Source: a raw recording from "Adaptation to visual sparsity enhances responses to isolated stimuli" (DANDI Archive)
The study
The authors image genetically targeted neurons of the motion-vision pathways in the optic lobe of living, head-fixed Drosophila while the fly views light and dark patterns. They ask how these neurons adapt to stimulus sparsity, that is, whether contrast changes are rare and isolated or dense.

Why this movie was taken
It is one of many recordings covering several cell types of the ON (brightening) and OFF (darkening) pathways, and was not chosen for what it shows. Here Tm2 neurons (OFF-pathway medulla cells) express GCaMP6f, brighter when calcium rises, in a female 2-7 days old (listed genotype w_+;R28D05AD_UASGC6f;R82F12DBD_+). One two-photon plane, 930 nm excitation. Top: fluorescence. Bottom: difference from each pixel's clip median (grey none, white brighter, black dimmer). First minute (0 to 59.69 s) of a 15 min recording; 195 frames, each averaging 4 raw frames, about 0.31 s apart at the stated 13 frames/s (the file also carries a conflicting rate of 3). Background was subtracted and images smoothed; alignment jumps were undone in 98 raw frames, so remaining whole-image jumps or paired black and white edges may be motion. Stimulus identity and times are not recorded; spatial scale is unknown and orientation may be rotated or mirrored.

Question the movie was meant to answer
Does calcium in Tm2 neurons change during the recording, and if so where, when and in which direction?

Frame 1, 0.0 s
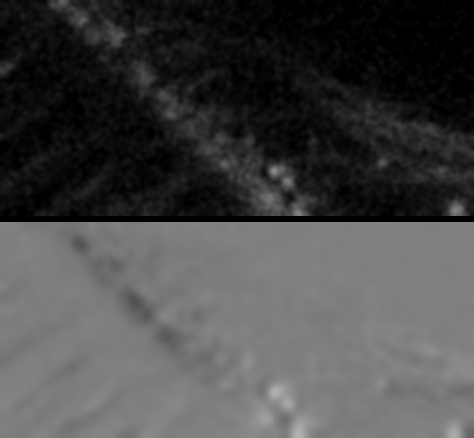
Tm2 neurons carry darkening signals through the fly's optic lobe. From other work, each visual column holds one Tm2 cell that projects to the lobula and contacts T5 dendrites there (PMC6797552). Dimming depolarises the lamina neuron L2, which excites Tm2 in the medulla, and the Tm2 axon delivers a brief OFF signal to T5, where motion direction is computed. Depolarisation opens calcium channels, so GCaMP6f brightens with OFF responses and lags slightly as calcium is cleared. The experiment asks how sparse or dense contrast changes alter such responses.

Here many labelled Tm2 neurites converge in a patchy diagonal band, probably one synaptic layer where arbors of neighbouring columns sit side by side. Well-separated compact spots, faint now, stud one end of the band, while the arbors toward the opposite, far end look more granular; the spots could be boutons, swollen neurites or cell bodies. Fainter oblique strands on one flank probably are axons or neurites running between layers, and a separate sheaf lies beyond the other flank.

The cells start at low fluorescence. From the compact-spot end through the middle of the band the arbors are about 35 to 45% dimmer than their one-minute median, so they probably begin with less calcium than they typically have later. A small cluster at the far end is brighter than its median, but the dark gaps beside it leave displacement as an alternative to raised calcium. One frame cannot establish a response.

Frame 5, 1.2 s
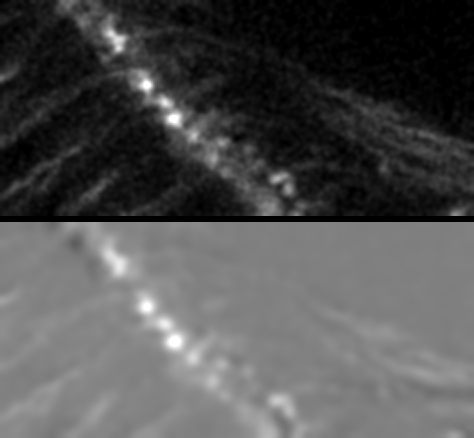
Calcium rises together across most of the Tm2 band, rather than column by column. Mid-band, granular and far-end arbors all climb within 0.3 to 0.6 s and stand roughly 45 to 100% above their median by 1.2 s. The strands beside the band brighten with them, as expected if whole cells depolarise at once. Only the compact-spot end stays near its median.

Local differences do not add up to a travelling order. The far-end cluster is brightest at 0.3 to 0.6 s and then fades while the mid-band keeps climbing, and a side cluster next to the compact spots appears only at 1.2 s. The tissue is still shifting in these frames, so a changing plane could explain both.

A Tm2 recording from a second fly also starts low and rises over the same first second, so defocus of the first frame is a poor explanation for the dim start. A shared cause at the start of recording is likely, perhaps a dark display or the scanning light itself, but neither was recorded.

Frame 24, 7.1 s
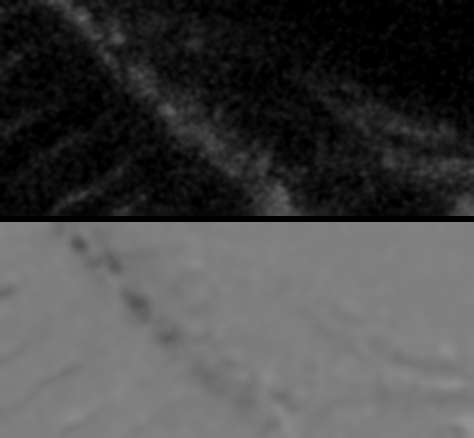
The Tm2 arbors hold calcium high until 4.0 s, drop back together, and then begin a weaker flicker shared along the band. The mid-band stays bright throughout the plateau, while the far end, weaker at 1.2 s, roughly doubles its excess by 3.1 s. GCaMP6f normally decays within a second, so the plateau probably needed continued or repeated calcium entry. By 4.3 s most of the band is at or below its median, and although displacement exaggerates that frame, the band has settled near median by 5.2 s while the axon-like strands remain distinct. A second fly's Tm2 cells show a plateau ending at the same moment, so the fall probably marks the end of a visual or start-of-recording drive.

From 5.8 s most of the band lifts and dips within one or two frames: up at 5.8 and 6.5 s, and down to about a quarter below its usual level at 7.1 s. The strands follow, and the second fly lifts and dips at these times too although its tissue moves differently. Whole-field light changes seen by many columns at once are therefore more likely than defocus, even though the 7.1 s frame also looks blurred.

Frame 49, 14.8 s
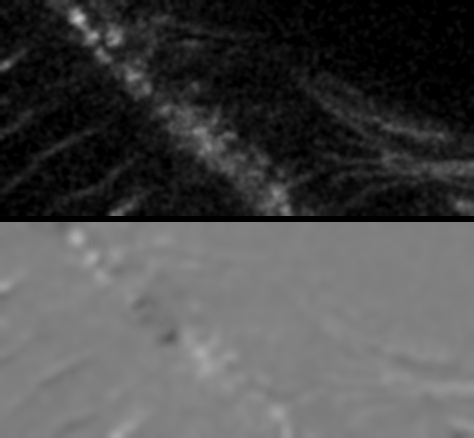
The Tm2 arbors keep flickering as a group around their median, with no return of the plateau. Most of the band lifts for single frames, as at 8.6 and 12.6 s, and falls about 25 to 30% below its usual level at 8.9, 11.1, 12.3 and 12.9 s, while the strands scale with it. Many of these ups and downs recur at the same moments in a second fly's Tm2 cells, so whole-field light changes reaching many columns together probably drive them. GCaMP6f is too slow for such sharp dips to be pure calcium clearance, so alignment errors may exaggerate individual frames.

One change is local. At 7.7 s the compact-spot end rises about 70% and the strand nearest it brightens similarly, while the rest of the band stays near its median; both are nearly back by 8.3 s. The shared rise in arbors and strand favours calcium in a few columns, but it has no counterpart in the second fly and the spots have a dimmer flank, so displacement remains possible.

At 14.8 s the granular stretch rises about a third above its median while the neighbouring mid-band arbors lie below theirs. Columns viewing different points could differ this way, but a shifted plane could contribute, and this single frame makes the response only tentative.

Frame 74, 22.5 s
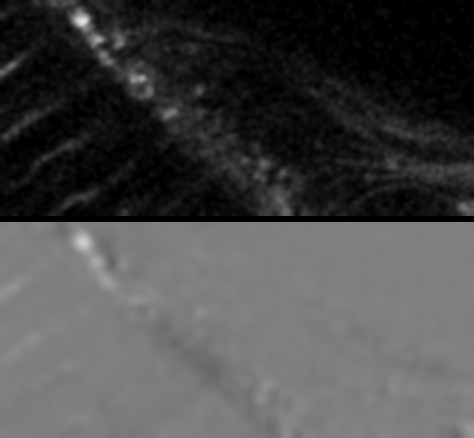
The shared flicker of the Tm2 columns dies down, and the middle and far part of the band settles at low calcium. The rise at 14.8 s is gone by 15.1 s, when the whole band dips. Further shared lifts follow at 15.4 and 16.6 s, the latter about 30% and matched at the same moment in a second fly's Tm2 cells. After about 17 s frame-to-frame variation falls by roughly half in this fly and even more in the other, as if the whole-field light changes that probably drove it have stopped.

From 18.5 to 22.5 s the granular and far stretch stays about 20 to 40% below its median despite changing alignment, which suggests little OFF drive. The second fly does not show this sustained low so clearly, so a slow plane shift could contribute, and active hyperpolarisation would be a guess.

One mid-band arbor shows a ring-like profile with a dim core at 20.0 to 22.5 s, probably neurites around a column's centre, without a sustained rise. The compact spots brighten by about 20% at 22.2 to 22.5 s while the mid-band stays low. Local calcium entry could do this, but a dark flank and brighter nearby strands suggest that displacement contributes.

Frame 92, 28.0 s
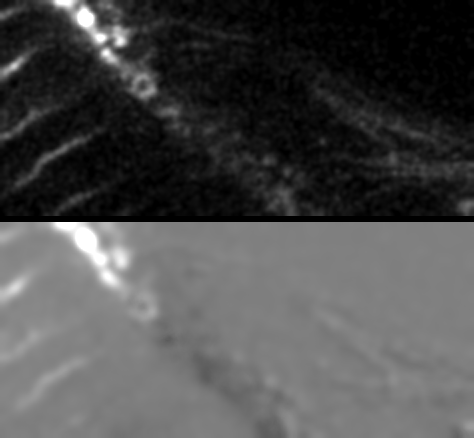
Tm2 neurites at the compact-spot end undergo a strong calcium rise, the largest so far, after calcium along the band had sunk. From 24 s most columns slip below their quiet level, reaching about 40 to 50% below median from the ring-like arbor through the granular stretch at 25.8 to 26.2 and again at 27.7 s. Blur adds to this, but a second fly's Tm2 cells dim over the same seconds, so weak OFF drive or suppression by brightening is likely. In other work Tm2 calcium falls when a bright bar crosses its receptive field (PMC8371135).

By 28.0 s the spots and a neighbouring side cluster stand about 200% above median, and the ring-like arbor brightens modestly. The rest of the band stays low, so the drive is confined to neighbouring columns, probably ones viewing a local darkening. The outermost strip at 26.2 and 27.1 s looks like alignment fill, which hides the earlier level there, but spots beyond it also rise. The second fly's same end flares at this very frame, which argues strongly against refocusing and for a visual drive.

The strand nearest the active end brightens most, as if axons of the same cells share the depolarisation. I earlier took strand brightening as a sign of displacement; it could partly be calcium.

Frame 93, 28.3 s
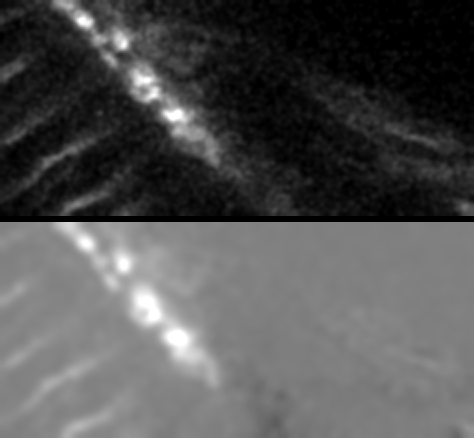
Calcium now rises in the next Tm2 columns along the band while it falls at the end that led, so the response has travelled across several columns within about 0.3 s. The ring-like arbor, only modestly bright at 28.0 s, flares along with the neighbour beyond it, and a weaker rise tapers off toward the far end, which stays below its median. The compact spots lose much of their brightness but remain raised, as does the side cluster.

A dark edge sweeping across the eye would probably produce this order, since Tm2 cells map visual space column by column. The strands tentatively agree: the one nearest the leading end dims while one farther along brightens, as if each axon follows its own column.

The ring stays in place, so sideways displacement cannot explain its flare. However, its added lobe and softer strands suggest a slight plane shift, which may exaggerate the spots' rapid fall.

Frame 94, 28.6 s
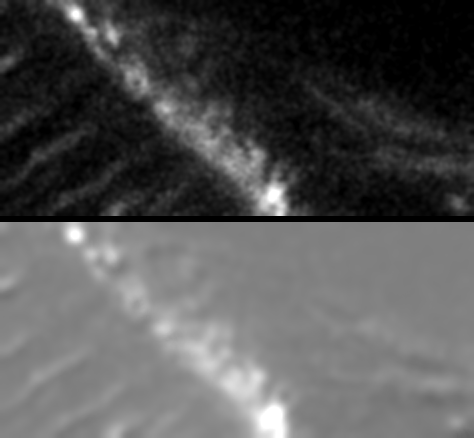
Calcium now rises in the Tm2 columns of the far half while the mid-band group that led at 28.3 s falls, so the response has continued the length of the visible band in about 0.6 s. The far end, below its median one frame earlier, holds the strongest new signal at more than 200% above median, and the granular stretch before it has risen to about 140%. The ring-like arbor and its neighbour drop by half but stay above median, as expected while calcium is being cleared.

This third step in the same direction strengthens the idea of a dark edge crossing the eye. A second fly's Tm2 columns light up in the same order over the same frames, which ties the wave to the stimulus rather than to activity generated within this brain. The opening response had no such order, so it was probably driven differently.

The tissue has shifted slightly, yet the matching far-end position was faint at 28.3 s, so sideways displacement cannot create the new peak. A focus change could still exaggerate the mid-band's fall and the far half's broader texture. One compact spot remains bright, so that end has not fully recovered.

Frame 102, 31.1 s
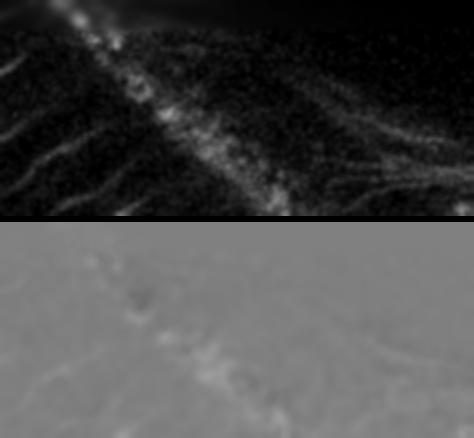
The Tm2 arbors now clear the calcium from the travelling response, and no new wave follows. The far end, recruited last, peaks at 28.9 s and loses nearly half its excess by 29.5 s. The whole band then sinks over about two seconds, until by 31.1 s it is close to its median. The ring-like arbor and compact-spot end are back at baseline by 30.8 s, while the granular stretch and far end stay about 25 to 30% raised, so recovery roughly follows recruitment order. The strands and ring are still sharp at 31.1 s, which rules out defocus as the main cause.

The tail outlasts what GCaMP6f usually shows after a brief pulse, so residual calcium entry or slow clearance is likely. The strands also dim while staying sharp, which supports axons sharing the depolarisation.

The fall is not smooth. The ring-like arbor and its neighbour, about 70 to 90% above median at 28.6 s, lift again to about 110% at 29.2 s. The sharper plane contributes, but the second fly's middle columns also lift again at 29.2 s, so a brief renewed OFF drive is likely.

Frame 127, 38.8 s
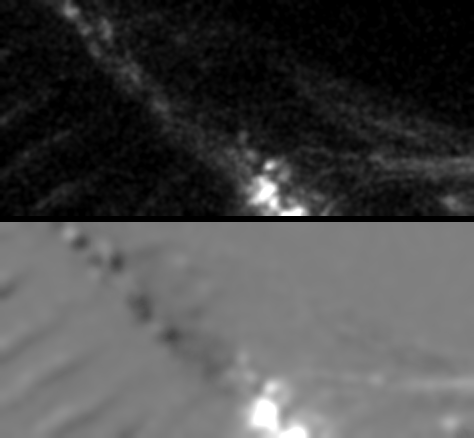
The Tm2 columns at the far end of the band undergo an intense local calcium rise, just after calcium had fallen along the whole band. Small lifts at the compact spots and ring-like arbor at 32.3 s are close to the usual flicker, and at 35.1 and 36.3 s the band lies only slightly below its median, so OFF drive is probably weak.

From 36.9 s calcium then drops well below this quiet level, first at the compact-spot end and by 38.2 s everywhere, to about half the median. The strands dim too. A plane shift contributes around 38 s, but the decline starts before the tissue moves much and a second fly's Tm2 columns dim over the same seconds. Suppression by brightening would fit, since other work finds that Tm2 calcium falls to bright bars (PMC8371135).

At 38.8 s the rest of the band stays dim while the far end reaches nearly 200% above median, strong but less than its own peak at 28.9 s. Allowing for the tissue's shift, the bright cluster matches the former far-end patch, and the second fly's far end flares in the very same frame, so strong depolarisation is much likelier than a bright structure carried into the plane. The leading columns show no preceding response here, so this does not repeat the earlier wave.

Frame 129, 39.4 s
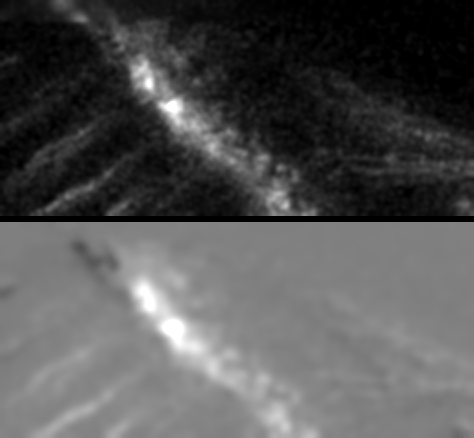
Calcium now sweeps through the Tm2 columns in the reverse direction, from the far end toward the compact-spot end. At 39.1 s the far end is still more than 200% above median, though its brightest spots have dimmed, while the granular stretch beside it flares. By 39.4 s both are fading, and the ring-like arbor and its neighbour, at or below median one frame earlier, become the most strongly raised columns. A dark edge crossing the eye opposite to the one at 28 s would probably do this. Tm2 cells themselves are known to respond to darkening either way; T5 extracts direction by comparing columns.

The strands follow the same order, the one nearest the far end brightening first and those farther along next, as expected if axons share each column's depolarisation. A second fly's columns repeat this order over the same frames, so the 38.8 s flare was the start of a real, stimulus-driven wave, although focus shifts may distort amplitudes. The compact-spot end has not responded, but alignment disturbs it.

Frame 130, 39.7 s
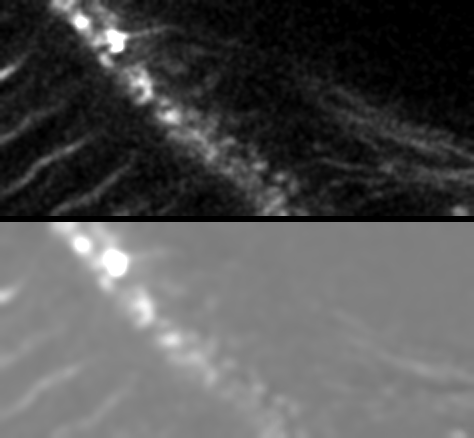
The reversed calcium wave now reaches the last visible Tm2 columns. The compact spots and the side cluster, below their median at 39.4 s, become the brightest structures, while the ring-like arbor and its neighbour lose part of their signal and the far end, about 40% above median, has lost most of its own. The response has therefore crossed the visible band in about 0.9 s since the far-end flare, opposite to the 28 s order. This supports a dark edge moving the other way across the eye, though the stimulus remains unrecorded.

The strand nearest the compact-spot end flares while the one nearest the far end dims, again as if axons follow their columns. A thin neurite also appears, attached to the side cluster.

The plane is sharper, with the ring's dim core and the sheaf clearer, so refocusing probably inflates the spots. It cannot easily explain the simultaneous decline of the ring and far end. Poor alignment and focus probably hid the true onset here at 39.4 s.

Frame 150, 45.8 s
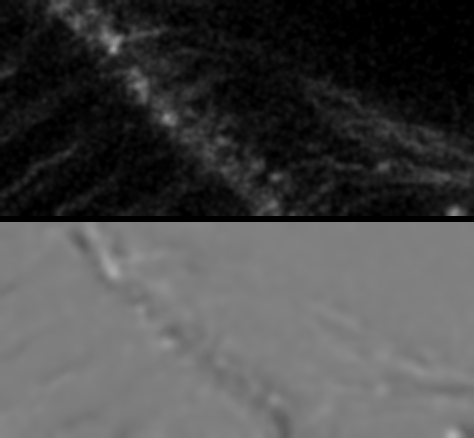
The Tm2 columns now clear the calcium from the reversed wave, and only smaller, local activity follows. The compact spots and side cluster, last to be recruited, lose most of their signal by 40.6 s, and the strand that flared with them fades too, as expected if axon and arbor share one depolarisation. The ring-like arbor and its neighbours stay moderately raised through 42.8 s, even strengthening at 41.8 s while the compact-spot end falls to or below its median. Residual or renewed calcium entry could explain this, but the side cluster's thin neurite disappears at 41.8 s, so the plane has shifted.

At 43.7 s the side cluster brightens again while the mid-band is near its median, then fades by 45.8 s. Its neurite is visible at both times, so refocusing alone is a poor explanation; a weaker, local OFF response is likely. No ordered spread follows. By 45.8 s most columns are near their median, with paired edges marking displacement, so OFF drive is probably weak again.

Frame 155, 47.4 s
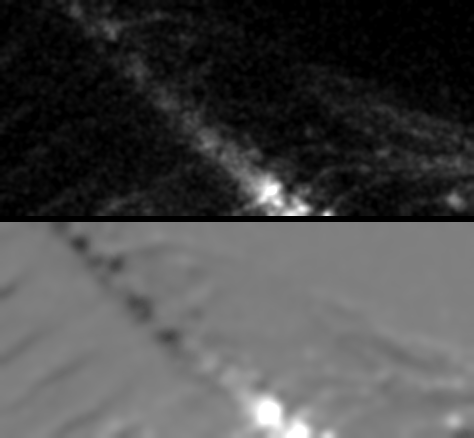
Calcium surges in the Tm2 columns at the far end of the band, probably starting a second wave in the reversed direction, after the whole band had dimmed. From 46.2 to 47.1 s most columns fall about 40 to 50% below median, with only the mid-band flickering back at 46.5 s. Blur and displacement are strong by 47.1 s, but the strands and ring are still distinct at 46.5 and 46.8 s. A second fly's Tm2 columns dim by similar amounts over the same second. As before the 38.8 s flare, suppression by a brightening that precedes the dark stimulus would fit, though the light was not recorded.

At 47.1 s a faint rise appears at the edge of the imaged band, just past the far-end columns. By 47.4 s the far end is almost 200% above median and the granular stretch beside it begins to rise, as if excitation is entering from columns outside the view. In the second fly the same end fires one frame earlier, so the surge follows the stimulus rather than a change of plane.

The mid-band and compact-spot columns remain below their median. The tissue has also moved, bringing more far-end columns into view, but displacement alone would not readily explain the graded rise in the granular stretch. Spread through the mid-band is not yet visible.

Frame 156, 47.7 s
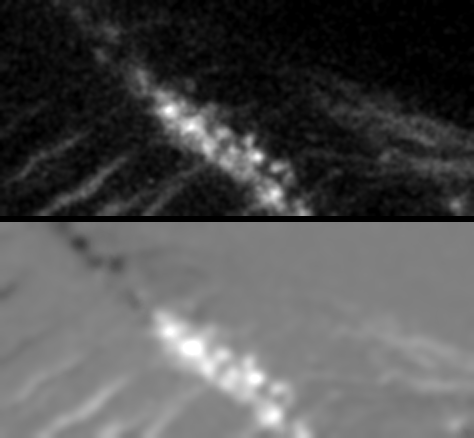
Calcium now spreads through the granular stretch and into the mid-band Tm2 columns, so the surge at 47.4 s was the start of a second reversed wave. The far-end cluster stays in place but loses part of its extreme brightness, and the columns at the edge of view fade more. Two mid-band arbors, one of them below its median 0.3 s earlier, become among the brightest. The compact-spot columns remain below their median, so the active stretch ends abruptly, as expected if a dark edge has not yet reached their part of visual space.

Strands beside the band brighten too, probably because axons share the depolarisation. However, the sheaf also brightens slightly and everything is sharper, so refocusing adds to the granular texture and strand signal. It cannot easily explain a falling far end and an inactive compact-spot end beside a strongly raised middle. The order and pace resemble 39.1 to 39.4 s, suggesting a similar stimulus has returned.

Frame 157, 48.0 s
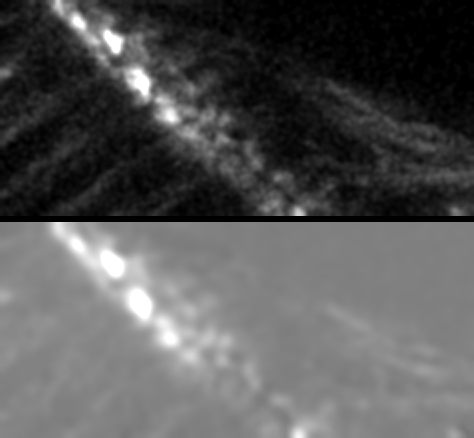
The second reversed calcium wave now reaches the compact-spot end, completing its passage along the visible Tm2 columns about 0.6 s after the far-end surge. The ring-like arbor, the side cluster and the compact spots, all at or below their median at 47.7 s, now stand about 150 to 200% above it. The mid-band arbors beyond the ring stay strongly raised. The granular stretch falls to about 60% and the far-end cluster to about 20% above median, so calcium is being cleared where it rose first. One spot at the edge of view beyond the far end stays bright, perhaps from slower clearance or displacement.

This repeats the 38.8 to 39.7 s order, strengthening the idea that a similar dark edge returned, moving the same way.

The strands hand over in the same order: those nearest the far end dim while those near the compact-spot end brighten, as if axons follow their columns. They also blur and shift, so a plane change contributes. The sheaf stays visible, and refocusing could inflate the spots but would not easily reproduce this order.

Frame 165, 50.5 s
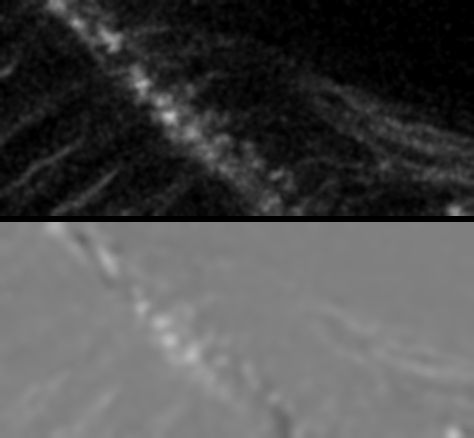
The Tm2 columns clear the calcium from the second reversed wave, and a weaker rise then lingers in the middle of the band. Recovery again follows recruitment: the mid-band arbors lose most of their excess by 48.3 s, while the side cluster, reached last, stays intense and falls by 48.9 s. So much loss in 0.3 s is fast for GCaMP6f, and strands and the side cluster's neurite sharpen at the same time, so a plane shift probably exaggerates it.

The granular stretch, near its median at 48.3 s, rises modestly at 48.9 s. The strongest excess then shifts to the neighbouring mid-band by 50.2 s, and both fade slightly by 50.5 s. Strands are already sharp at 48.3 s, so refocusing alone explains this poorly; a slower, weaker OFF drive or renewed calcium entry is possible. The ring-like arbor's late strengthening at 41.8 s was similar. Paired edges at both ends indicate displacement, not inhibition.

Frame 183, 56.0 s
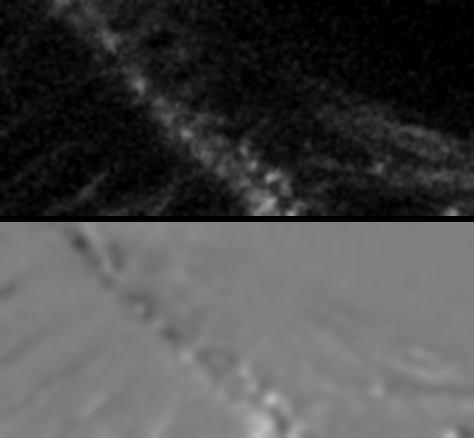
The weak, late rise in the Tm2 columns probably moves on toward the compact-spot end, then calcium falls below its quiet level along the whole band. The mid-band excess of 50.5 s shrinks by 51.4 s as the side cluster brightens, and the ring-like arbor stays raised until 52.3 s. With the earlier granular rise, this resembles the reversed wave, but weaker and spread over about 2.5 s. A slower dark edge could cause it, but the cluster's neurite also sharpens, so a plane shift may inflate its peak.

The decline reaches the compact-spot end by 54.2 s, the ring and mid-band by 54.8 s and the far end by 55.4 s, each about 40 to 50% below median, and the strands dim as well. A second fly's columns sink over the same seconds, as both flies' columns did before the 38.8 and 47.4 s surges, so blur is not the main cause. Suppression by brightening would fit.

At 56.0 s the far end is about 40% above median, having been 40% below it at 55.4 s. Strands here are blurred, but the second fly's far end flares in the same frame, so a brief local OFF response is likely even though no spread has yet followed.

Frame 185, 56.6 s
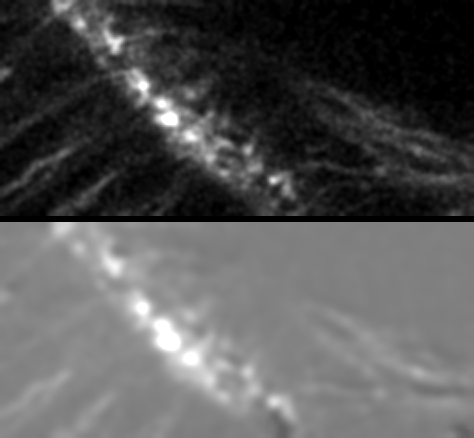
Calcium sweeps through the Tm2 columns again, this time in the 28 s order, starting at the compact-spot end. At 56.3 s the compact spots and side cluster, near or below their median 0.3 s earlier, flare intensely. The ring-like arbor brightens with them while the granular stretch stays below its median. By 56.6 s the leading group has lost much of its signal, the ring-like arbor remains bright, and the mid-band arbors beyond it become the strongest. The granular stretch is moderately raised, so the front is probably entering it. The far-end brightness at 56.0 s therefore did not start this wave.

A dark edge crossing the eye opposite to the 38 and 47 s waves would fit, so the same Tm2 cells respond to either direction.

The strands follow roughly the same order, supporting shared depolarisation along axons. However, strands and sheaf all sharpen at 56.6 s, so refocusing probably inflates the mid-band and granular signal, though it cannot easily explain the simultaneous fall at the leading end. A far-end peak is not yet established.

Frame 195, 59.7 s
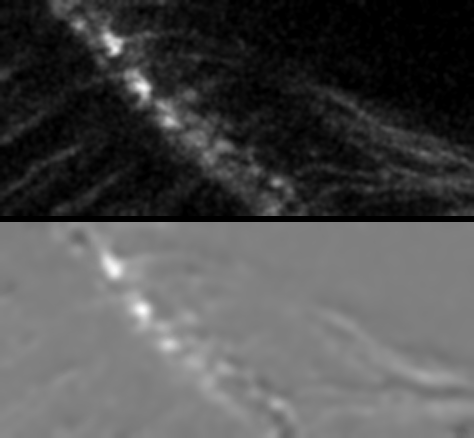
The travelling response reaches the far-end Tm2 columns, and most of the band then clears its calcium slowly. The far end, below median at 56.6 s, peaks at 56.9 s more than 250% above it and is still strongly raised at 57.2 s, by when the mid-band arbors and granular stretch have lost most of theirs. This supplies the missing far-end peak and completes the 28 s order within about 0.6 s. Strands stay visible, so defocus alone cannot explain the exchange.

The far end is near its median by 58.8 s and the granular stretch also declines, but the ring-like arbor, mid-band and side cluster stay raised, with the ring and mid-band lifting again to about 90 to 100% at 58.2 s. The side cluster dips at 58.5 s and returns at 58.8 s along with its neurite, so plane shifts contribute. A second fly's Tm2 columns also stay about 50% raised to 59.4 s, so continued OFF drive is more likely than slow clearance alone.

Over the minute, calcium in Tm2 rises column by column in four clear waves, two in each direction. Dark edges crossing the eye either way would explain them, though the stimulus is unrecorded. Most decreases are recovery, but before each wave calcium sinks to about half its median in both flies. Light-driven suppression is likely there, although the movie cannot show the voltage.

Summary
Tm2 neurons relay darkening: from other work, L2 excites one Tm2 per visual column, and Tm2 carries the OFF signal to T5. Calcium entry during depolarisation brightens GCaMP6f. Here, neighbouring columns lie side by side along the band, so a stimulus crossing the eye should appear as travelling calcium.

An opening rise (0.3 to 4.0 s) lifted most of the band together and ended abruptly. The band then flickered as a group until about 17 s and grew quieter. Four waves crossed the visible columns: one way at 28.0 to 28.9 s, the reverse way at 38.8 to 39.7 s and 47.4 to 48.0 s, and the first way again at 56.3 to 56.9 s. Before each wave calcium sank to about half its median. Afterwards it mostly cleared within seconds, with weaker late rises.

A Tm2 recording filed under another fly shows the opening plateau, much of the flicker, the dips and all four waves at the same times and in the same directions, although its tissue moved differently. A shared visual stimulus is therefore the likely cause. Moving dark edges would fit the waves, but the light was not recorded.

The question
Yes: Tm2 calcium changes, and the movie answers this clearly for the large events and partly for small ones. Increases of about 100 to 270% pass along the columnar band. At 28.0 s one end is intense while the rest stays low; 28.3 and 28.6 s show the advance. The reverse order appears at 38.8, 39.1, 39.4 and 39.7 s and again at 47.4, 47.7 and 48.0 s; the first order returns at 56.3, 56.6 and 56.9 s. Opposite changes in neighbouring columns, and the same order in a second fly, argue against displacement or focus as the main cause. Most decreases are recovery, but the falls at 25.8 to 27.7, 36.9 to 38.5, 46.2 to 47.1 and 54.2 to 55.4 s go below the quiet level and probably reflect suppression. Exact amplitudes and isolated single-frame changes remain unresolved, and the conflicting frame rate makes absolute speeds and decay times uncertain.

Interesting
1. Strands beside the band brighten in the same order as nearby columns (28.0 to 28.3 s, 39.1 to 39.7 s, 47.7 to 48.0 s). Calcium may rise along whole Tm2 axons, not just at terminals. Moderately sure, because focus contributes. Test: trace single labelled Tm2 cells and image with a calcium-insensitive red marker.

2. Calcium sinks to about half its median for one to two seconds before each wave, in both flies. A brightening before the dark edge could cause this, since Tm2 calcium falls to bright bars in other work (PMC8371135); such cells would report light as well as dark. Moderately sure that it is locked to the stimulus, less sure that it is inhibition, since displacement overlaps some dips. Test: record stimulus timing, present bright and dark edges separately, and image voltage.

3. From about 5 to 17 s the band lifts and dips as a group, and a second fly follows with a correlation near 0.7; then the flicker fades. Whole-field contrast changes could drive many columns at once, weakly compared with the later isolated waves, as if dense stimulation reduced each response. Low to moderate confidence, because alignment errors exaggerate single frames. Test: repeat dense flicker and isolated edges of equal contrast in the same columns.

